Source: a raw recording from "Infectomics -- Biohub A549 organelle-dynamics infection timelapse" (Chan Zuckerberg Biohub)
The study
Live A549 human lung adenocarcinoma cells carrying a fluorescent organelle reporter are imaged in 3D over time on Mantis, a combined label-free and light-sheet microscope, with or without virus. With this marker, the archive has six Zika virus fields (MOI 5, well B2) and six uninfected fields (well B1). Fields from one well can overlap, so they are not independent replicates.

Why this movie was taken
It is one of a systematic collection following organelles during infection, and was not chosen for what it shows. Cells received Zika virus at MOI 5. Top panel: fluorescence, green = TOMM20 (mitochondria), magenta = mCherry viral infection sensor. From general knowledge, not the record, such sensors are anchored in the endoplasmic reticulum and move to the nucleus when cut by the viral protease. Bottom panel: label-free phase of the same field, one plane. 66 frames, 30 min apart, 3.5 to 36 h after infection (archive timing); 0.186 µm per pixel. Fluorescence is a projection that may miss part of the cell depth, shown at gamma 0.7 with fixed contrast; bright parts can saturate. Bleaching, drift and focus are uncorrected.

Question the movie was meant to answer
Do sensor distribution, mitochondria and cell appearance change over time after Zika virus is added, and if so, when and in which cells?

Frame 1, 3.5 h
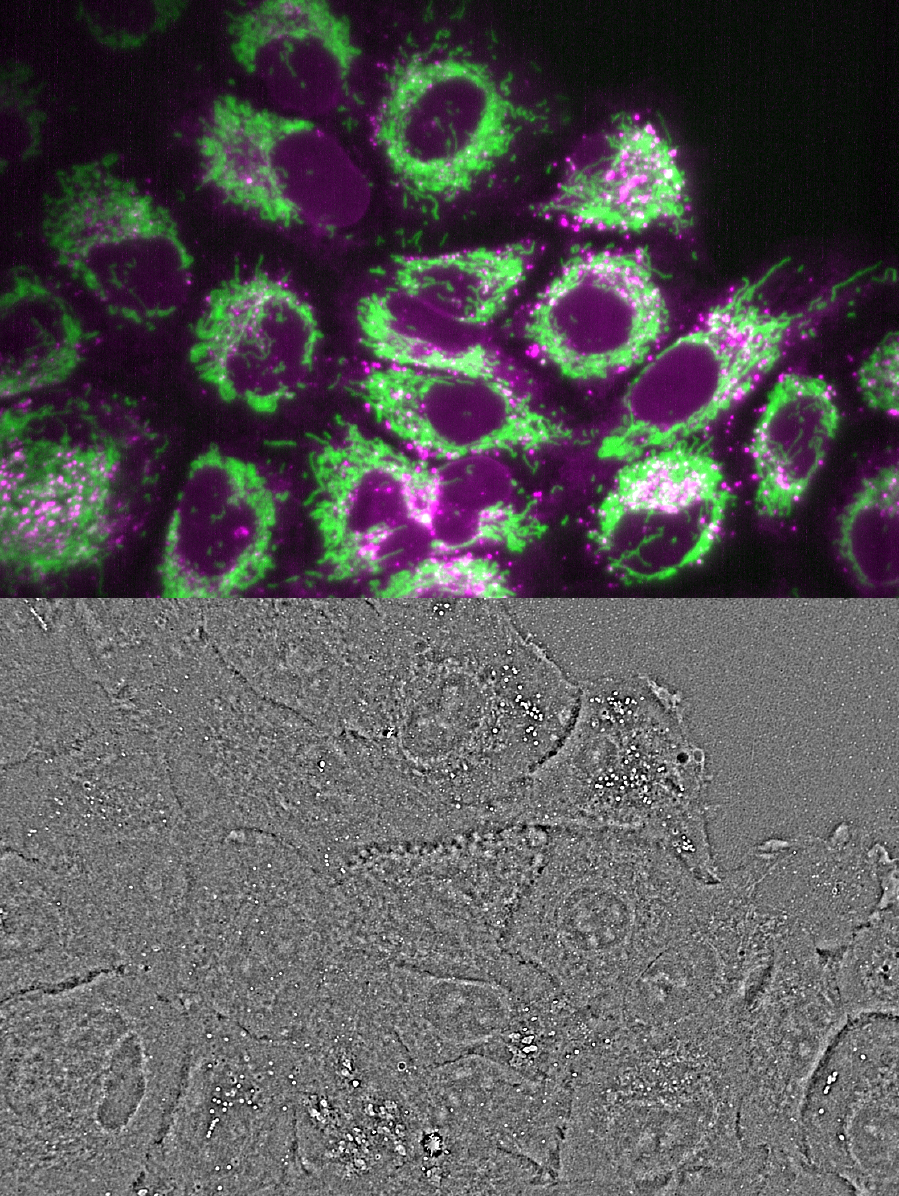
These A549 cells form an epithelial sheet with a free edge, and the experiment asks whether Zika virus takes over their cytoplasm. TOMM20, part of the import gate in the mitochondrial outer membrane, marks the organelles that supply ATP and also carry MAVS, an antiviral signalling hub. Zika enters by endocytosis, and its RNA is translated at the endoplasmic reticulum into a polyprotein that the viral NS2B-NS3 protease helps cut. If the sensor works as such sensors usually do, that protease should free mCherry to enter the nucleus (as in PMC9640912), reporting viral translation cell by cell.

At 3.5 h the cells look healthy. Mitochondria are mostly threadlike and packed around the nuclei, with tubules reaching into the periphery and some crossing over or under a nucleus. In phase the cells are flat and spread, with visible nucleoli. The edge cell and its neighbour hold refractile granules, probably lipid droplets or lysosome-related bodies; the coarser cluster among the crowded nuclei is dirt on the optics, since it sits in the same place in uninfected fields.

Nearly every nucleus already holds dim, even mCherry, as nuclei in uninfected fields also do. This is therefore baseline sensor rather than cleavage, and infection would have to show as a rise above it. The bright cytoplasmic mCherry puncta, denser in some cells, are probably lysosomes, where mCherry resists degradation. Nothing yet identifies an infected cell.

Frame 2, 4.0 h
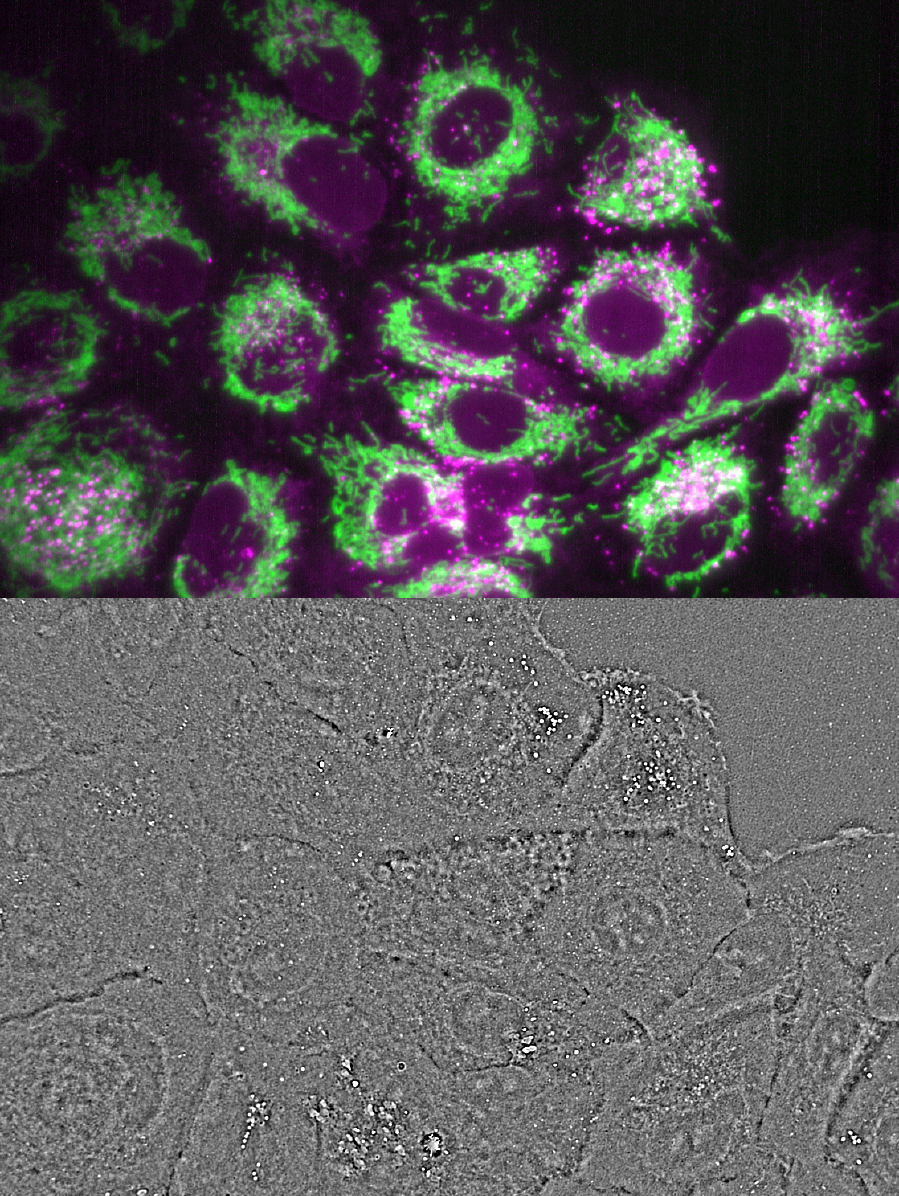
Cells near the gap are already moving and rearranging their organelles in ways that need no virus. The clearest case is the elongated cell near the free edge. In half an hour its nucleus advances about 10 µm toward the gap relative to its neighbours. The mitochondria behind it go from a blunt clump to a long bundle of parallel tubules, whose far end lies only about 7 µm farther back. The cell body is probably straining forward while its rear is still attached, drawing the mitochondria into a trailing tail along aligned microtubules; kinesin motors may add to the rearward reach. The tubules stay long, so this is stretching, not fragmentation.

In phase, a beaded row of vesicles along one cell border has become a broader patch reaching inward. They are perhaps macropinosomes formed at a ruffling margin and now moving inward, though a small focus shift could add to the change.

Nuclear mCherry shows no clear rise in any cell, and the puncta remain cytoplasmic. So there is no sign yet of sensor cleavage, as expected if little viral protease has been made by 4 h.

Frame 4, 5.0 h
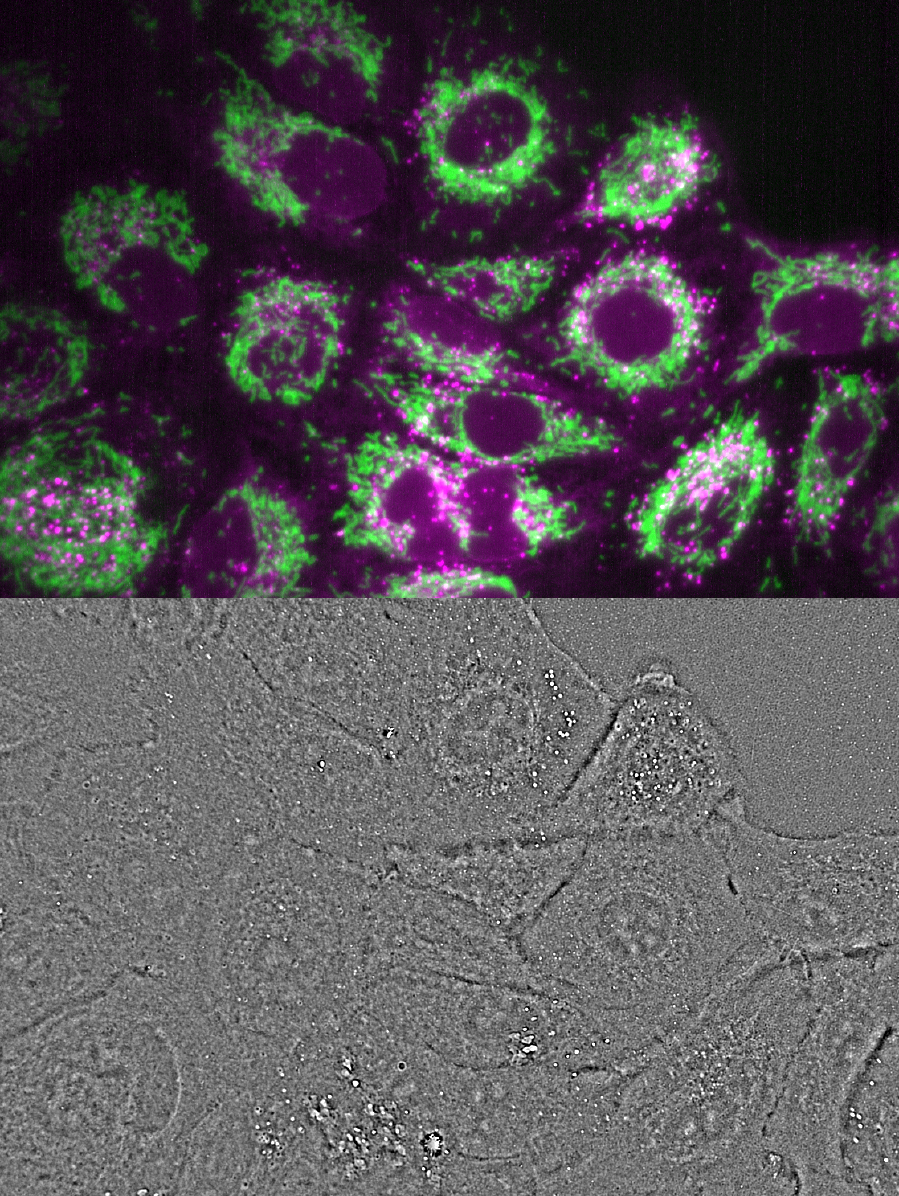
The elongated edge cell now pulls in its long rear process and keeps shifting toward the gap side of the sheet. Most of the withdrawal is over by 4.5 h, when the mitochondrial bundle has shrunk to a short stub, with a few tubules stranded along its former path. Its nucleus travels about 13 µm in the hour. This looks like rear retraction of a migrating cell, probably by actomyosin contraction after adhesions let go, with dynein perhaps helping to draw mitochondria in. The trailing tail was therefore held only briefly before the rear let go.

The neighbouring edge cell's mitochondria draw into a tighter oval, and its margin narrows to a blunt tip, suggesting partial contraction. The vesicle patch fades by 5.0 h, which suits short-lived macropinosomes, although focus could contribute.

Nuclear mCherry does not clearly rise in any cell, and mitochondria remain tubular. These changes look like ordinary motility, without evidence of infection.

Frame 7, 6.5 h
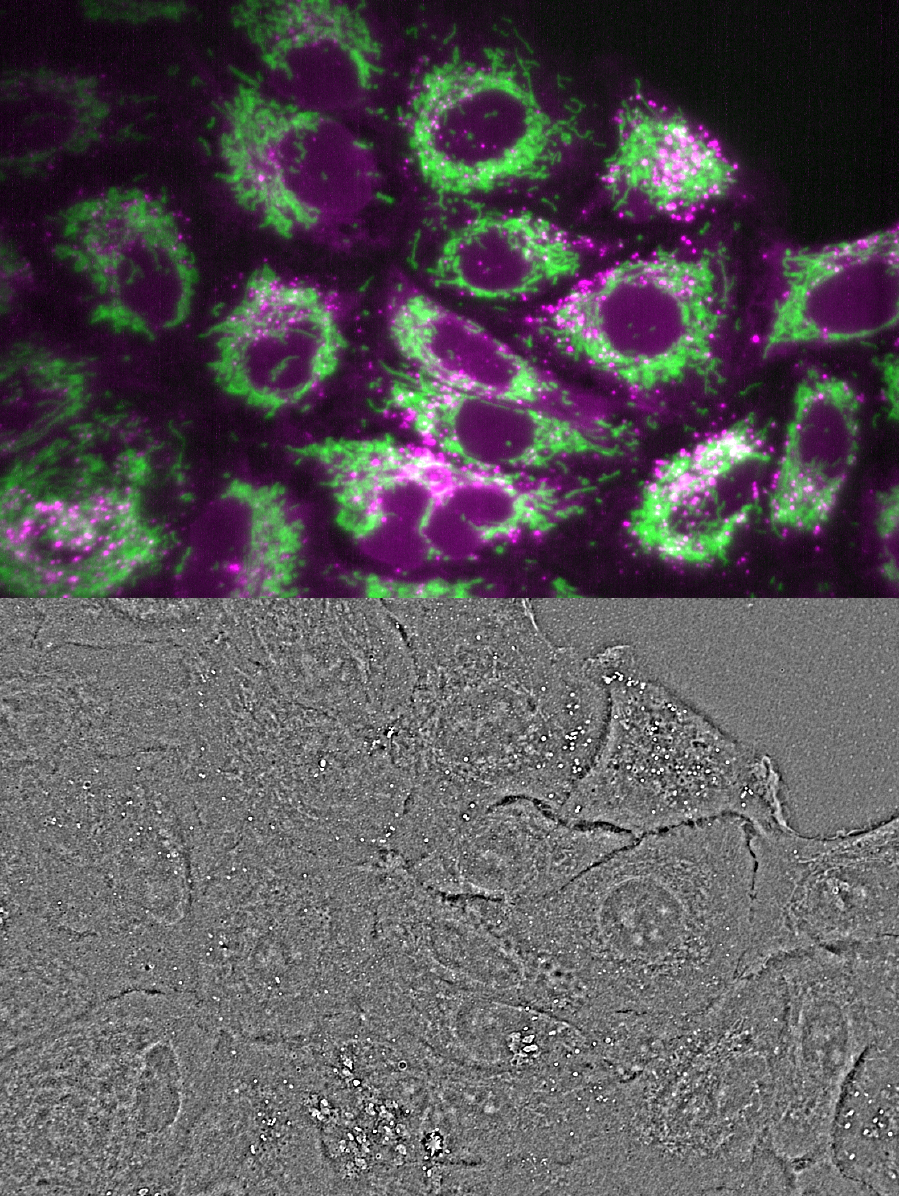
The sheet is still remodelling its shape, with cells contracting and spreading again. The edge cell that had contracted now re-spreads: ruffles form at both corners of its free margin by 6.5 h, and its mitochondria open from an oval into a broader patch, so that contraction was temporary. Just behind it, a small narrow cell becomes broader and flatter between 5.5 and 6.5 h. Its mitochondria go from a loose patch to a ring around a newly distinct nucleus, probably as the nucleus settles into a better exposed position.

The cell below it narrows by 6.0 h, packing mitochondria along one side of its nucleus, then partly relaxes. Its cytoplasmic mCherry brightens along with its nucleus, as expected if the cell thickens, so this is not evidence of cleavage. Small round vacuoles, perhaps macropinosomes, remain at its end.

In the crowded group of nuclei nearby, mCherry puncta gather beside the nuclei, perhaps lysosomes carried inward by dynein. No nucleus shows a convincing, selective rise, and mitochondria remain largely tubular.

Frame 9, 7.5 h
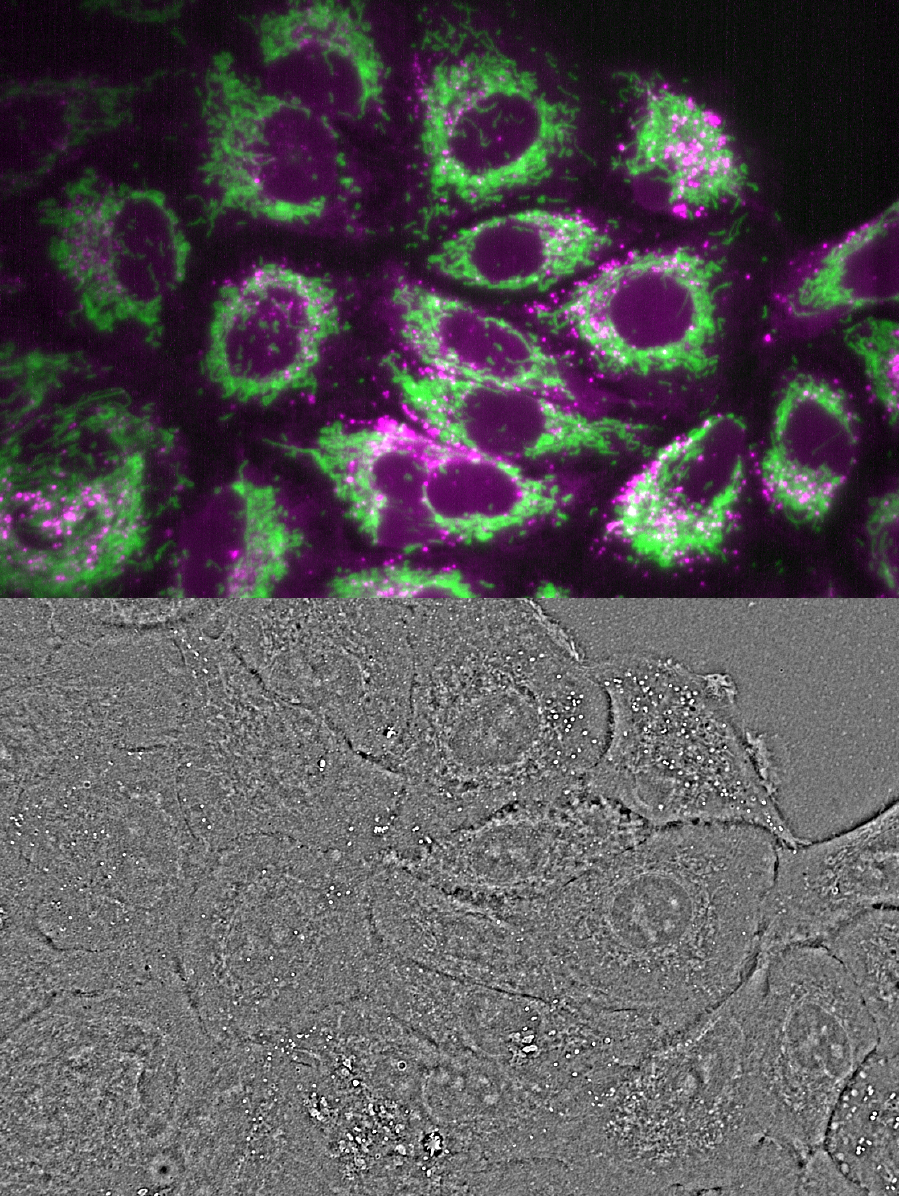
Two cells separate the nucleus from most of their other organelles, as cells often do when they polarise. In the re-spread edge cell, a dim nucleus emerges by 7.5 h at the side facing the sheet, while mitochondria and mCherry puncta cluster toward the gap, where ruffles persist. A few tubules had already run out along that free margin at 7.0 h. This suits a cell turning toward open space, probably with actomyosin moving the nucleus rearward. The puncta-rich cell inside the sheet does something similar: its nucleus shifts to one end, with mitochondria and puncta massed at the other. Its direction of travel is unclear.

The elongated edge cell keeps moving away along the gap and stretches thinner, still touching its neighbours. The narrow cell tapers at both ends as its borders turn beaded, perhaps from new macropinosomes. The vacuoles in the cell below it fade, consistent with short-lived ones.

No nucleus shows a selective mCherry rise, and mitochondria remain tubular, so infection is still not evident.

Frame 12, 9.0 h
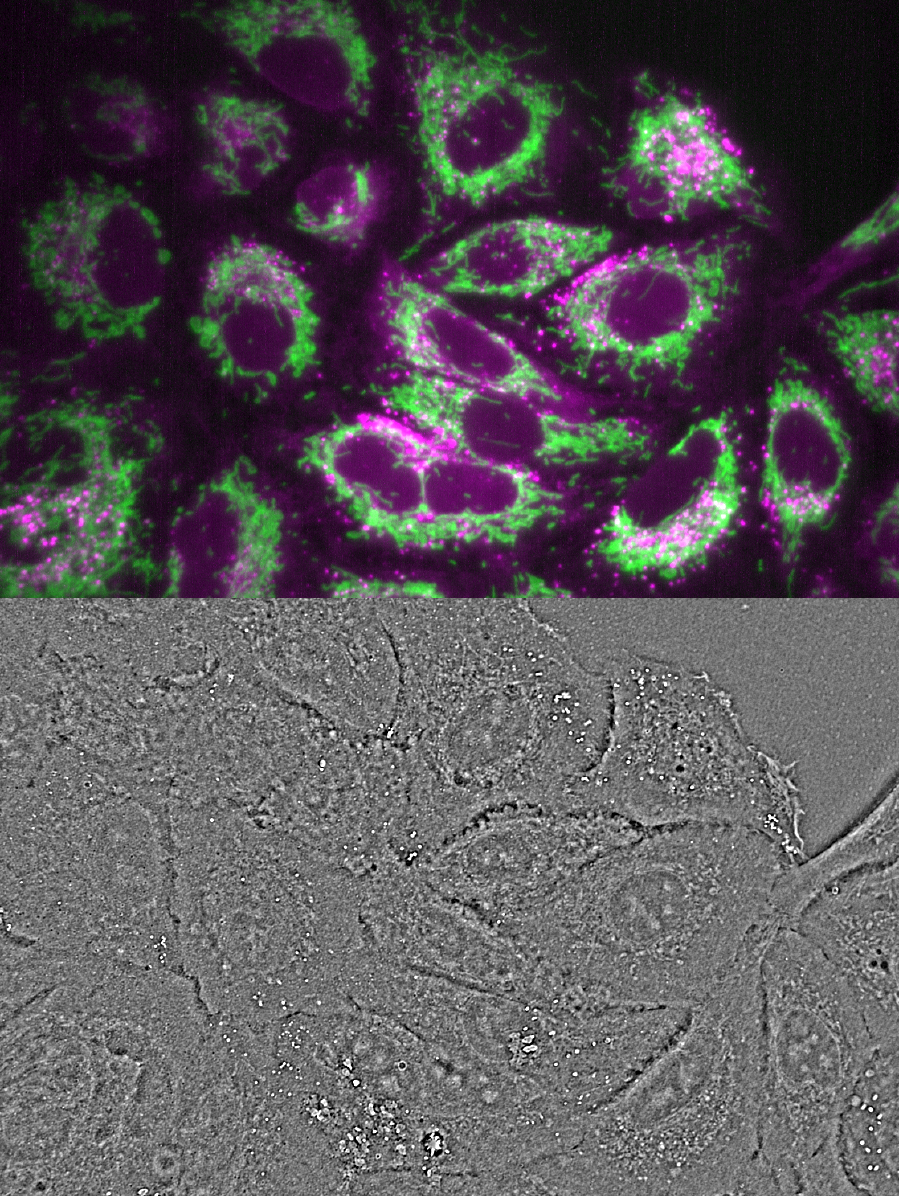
A cell inside the sheet divides. At 7.5 h it is flat, with a clear nucleus. By 8.0 h it has rounded up, with a strong refractile rim in phase and sparse, dimmer mitochondria in the projection, probably because much of it has risen out of the imaged depth. By 8.5 h two small daughters with scalloped borders sit side by side, and by 9.0 h those borders have softened as they respread, each with its own mitochondria. Actomyosin probably drives the rounding and the cleavage. The diffuse mCherry in one daughter fits a small, thick cell after nuclear breakdown, so it is not a cleavage signal.

Among the crowded nuclei, two now press together inside one mitochondrial belt, with a thin mitochondrial line between and shared puncta alongside. This is perhaps a binucleate cell, though two tightly apposed cells remain possible.

No nucleus elsewhere shows a selective mCherry rise, and mitochondria remain largely tubular. The division shows that at least this cell can still cycle, but not whether it is infected.

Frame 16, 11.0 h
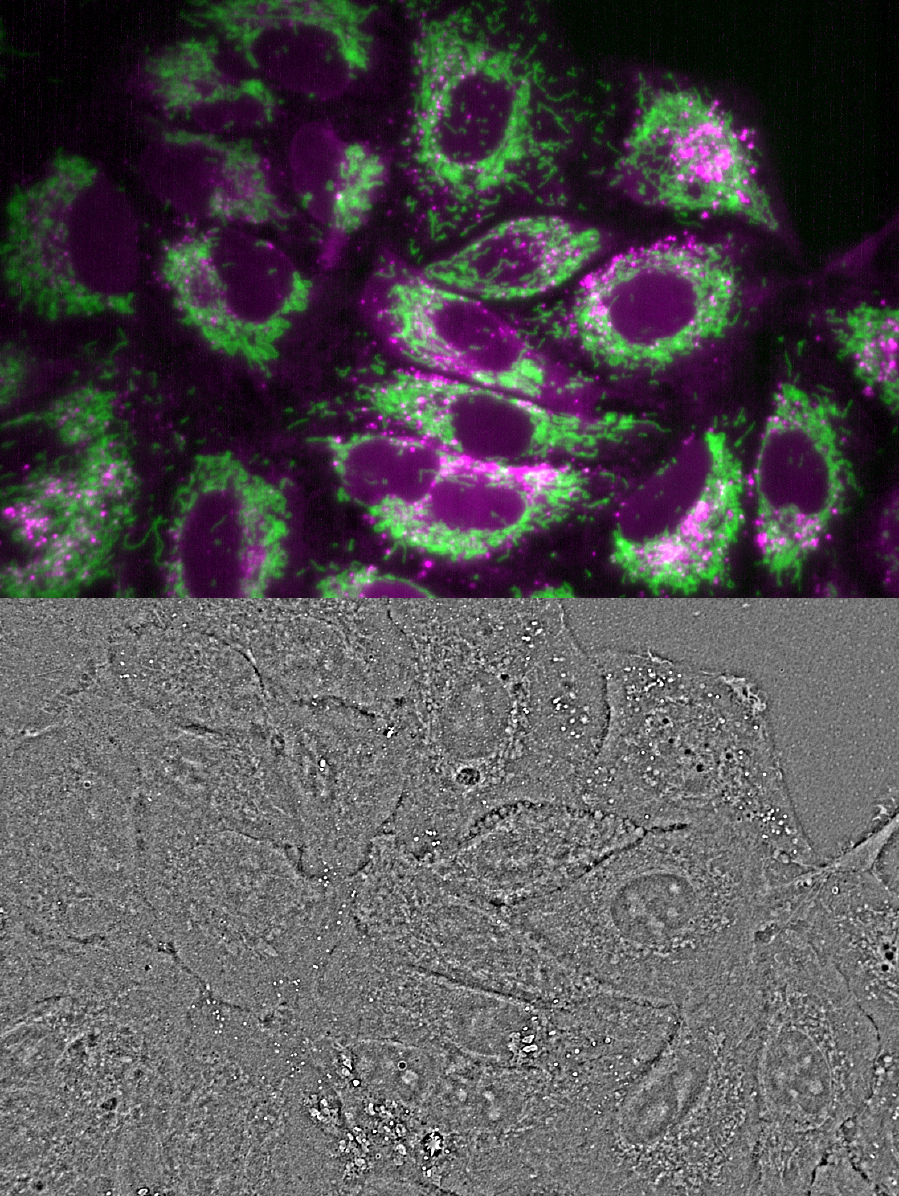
The two cells from the division re-spread into the sheet. Their phase borders flatten and mitochondria brighten as more of each cell returns to the imaged depth. They also seem to move apart, with a neighbour perhaps slipping between them, although crowding makes identities uncertain.

The closely paired nuclei slide from side by side to obliquely overlapping. The mitochondrial belt gathers beneath one nucleus, leaving the other's outer side nearly bare, so the pair looks less clearly like one binucleate cell.

At the gap, the edge cell smooths its ruffled margin by 9.5 h and ruffles again from 10.5 h, probably as actin-driven protrusion cycles. The elongated cell has carried its mitochondria out of the field, leaving a thin process. Near another nucleus, a round body about 4 µm wide becomes distinct, perhaps a vacuole.

Nuclear mCherry shows no shared rise by 11.0 h. The large oval nucleus among the central cells is about a tenth brighter than at 8 to 10 h while several other nuclei dim slightly, and one of the paired nuclei brightens where the two overlap, as expected when they add in projection. Mitochondria remain tubular, so infection is still not established.

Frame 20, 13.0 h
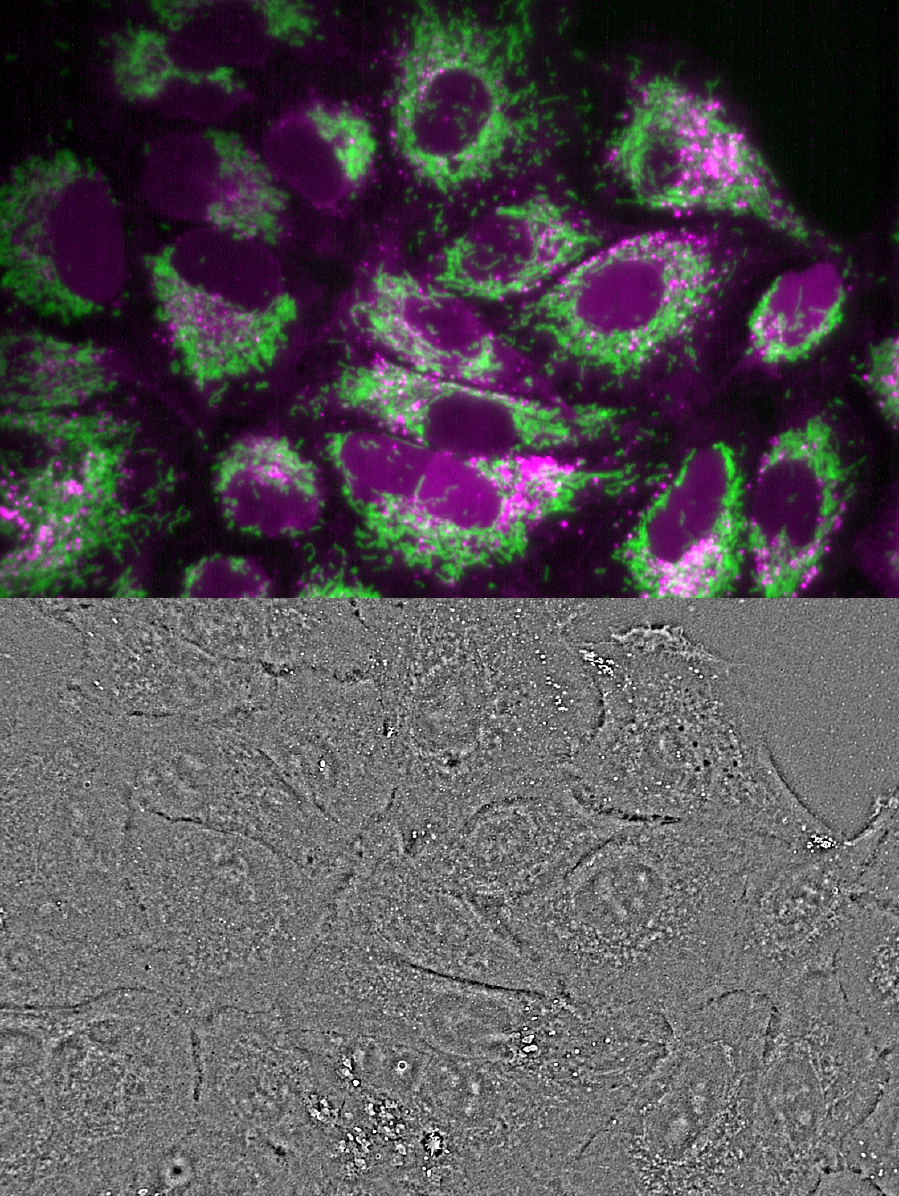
A second cell divides. The flat cell near the left of the crowded nuclei rounds up by 11.5 h, with a thick refractile rim and sparse mitochondria in the projection. By 12.0 h its rounded outline is gone and a small, puncta-rich cell is left in its place; by 13.0 h two small cells with distinct nuclei lie there, probably the respreading daughters. Cells in this well are therefore still cycling at 11 to 12 h.

A compact cell body moves in along the thin process at the gap from 12.0 h. This is probably the elongated cell returning, though a newcomer is possible. Its diffuse mCherry is bright, but a small, thick cell would look so.

The paired nuclei now overlap, and mCherry is brightest there because two nuclei add in projection. More interesting, the large oval nucleus nearby brightens gradually while its dim neighbour barely changes. That makes it a candidate for sensor cleavage, but the cell is also narrowing and may be thickening. Its mitochondria stay tubular.

